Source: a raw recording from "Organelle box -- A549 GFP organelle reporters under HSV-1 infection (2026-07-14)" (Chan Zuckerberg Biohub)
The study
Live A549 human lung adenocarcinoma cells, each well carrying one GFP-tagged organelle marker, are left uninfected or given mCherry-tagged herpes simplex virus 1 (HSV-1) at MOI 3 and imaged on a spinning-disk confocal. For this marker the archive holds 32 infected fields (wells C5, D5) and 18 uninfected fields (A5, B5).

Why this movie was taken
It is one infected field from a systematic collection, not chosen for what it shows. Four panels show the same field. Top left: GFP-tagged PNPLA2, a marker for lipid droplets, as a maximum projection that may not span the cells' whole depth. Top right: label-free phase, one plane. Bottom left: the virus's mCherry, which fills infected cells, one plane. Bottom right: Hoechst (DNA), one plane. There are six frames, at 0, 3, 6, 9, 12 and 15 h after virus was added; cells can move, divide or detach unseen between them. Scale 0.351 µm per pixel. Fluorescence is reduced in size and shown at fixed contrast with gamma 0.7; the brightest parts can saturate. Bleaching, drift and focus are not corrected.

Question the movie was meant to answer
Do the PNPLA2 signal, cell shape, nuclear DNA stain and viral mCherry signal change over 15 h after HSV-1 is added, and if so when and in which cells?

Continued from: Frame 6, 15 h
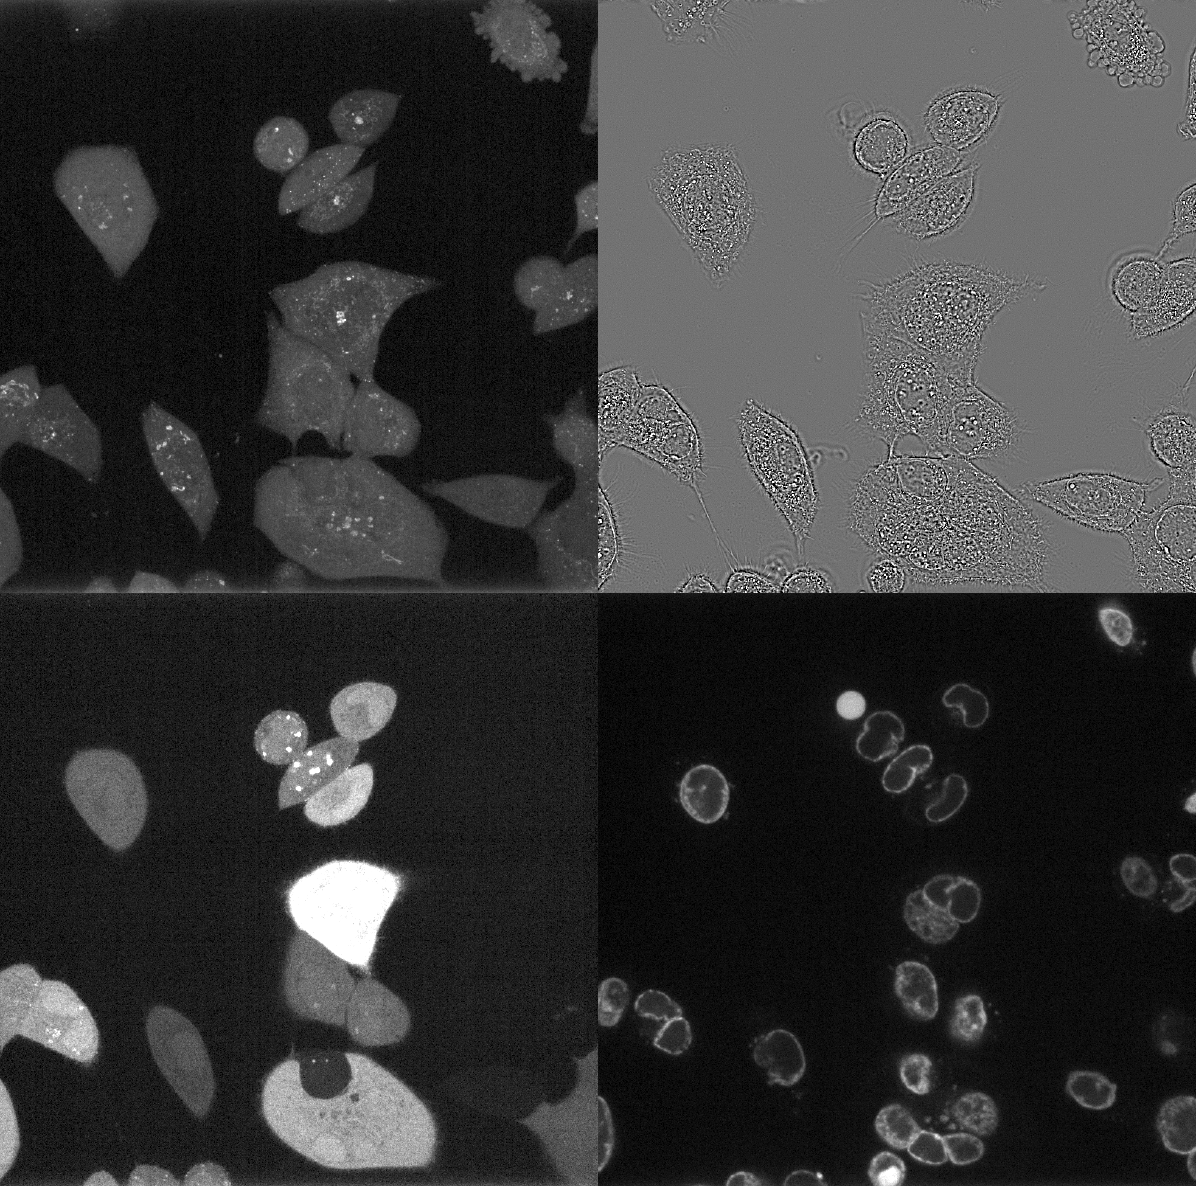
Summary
HSV-1 delivers its genome to the nucleus, expresses its genes and replicates there, displacing host chromatin; viral glycoproteins at the cell surface can fuse neighbours. At 0 h these A549 cells are spread, without detectable mCherry, and carry PNPLA2 puncta over an uneven soluble pool. By 3 h many have contracted, still without mCherry, while uninfected cells spread further. At 6 h mCherry appears, some nuclei have chromatin rims, and the central binucleate cell and most of the large lower mass have probably formed by fusion. From 9 to 12 h, mCherry spreads unevenly through the field, and two contracted cells that were barely positive at 9 h re-spread as their signal climbs. By 15 h many nuclei are hollow shells, probably filled by replication compartments, yet most infected cells remain attached and intact. One cell without detectable mCherry is blebbing, probably dying. PNPLA2 puncta persist, but at 12 h several infected cells also show it in nets or strands, and by 15 h it sits in fewer, coarser bodies. Droplets may be clustering, merging or being partly consumed; the enzyme's position alone cannot distinguish these.

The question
Largely answered. mCherry clearly changes: absent at 0 and 3 h, detectable at 6 h, then rising through 15 h, first in the central cell, one upper cell, an elongated cell at the left and the large mass. Hoechst moves to nuclear rims from 6 h, in about 60% of measurable nuclei by 15 h against 5% or fewer in uninfected fields, and sometimes before mCherry is detectable. Shape changes by 3 h: this and two other infected fields lost 8 to 16% of their cell-covered area while three uninfected fields gained 7 to 16%, so the contraction goes with virus exposure. Rounding, probable fusion and re-spreading follow. PNPLA2 changes least consistently: bright bodies coarsen between 6 and 15 h in all three infected fields but shrink slightly in the uninfected ones, with nets and strands at 12 h. Its haze dims by about a quarter in uninfected cells too, so dimming is not evidence of infection.

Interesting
1. Nuclei sharing cytoplasm stay out of step. In the central cell one is cleared from 9 h while the other keeps filled chromatin to 15 h; the large mass also holds both kinds. The second nucleus may have received few genomes or resisted replication. Moderately sure of the difference, less of fusion; test with membrane labelling, frequent imaging and ICP8 staining.

2. PNPLA2 passes through a thread-like stage. At 12 h it outlines nets or strands in two re-spread cells whose mCherry has only just risen, and by 15 h these are mostly replaced by coarse bodies; other infected fields show similar threads. The enzyme may move onto endoplasmic reticulum or onto rows of small droplets that then merge. In the large mass one 15 h body is a ring, and small mCherry holes lie near the cluster, hinting at real droplet growth, though the two channels' planes differ. Fairly sure of the threads, unsure of cause; test with a neutral-lipid dye and an endoplasmic reticulum marker in matched z-stacks, with and without an ATGL inhibitor.

3. The rounded upper cell forms mCherry aggregates early, but its diffuse signal rises only about 40% from 9 to 15 h, while two neighbours without large aggregates rise five- to sixfold and overtake it. It may be sequestering reporter in lysosomes or stalling infection. Fairly sure of the pattern, unsure of cause; test with LAMP1, LC3 and capsid staining.

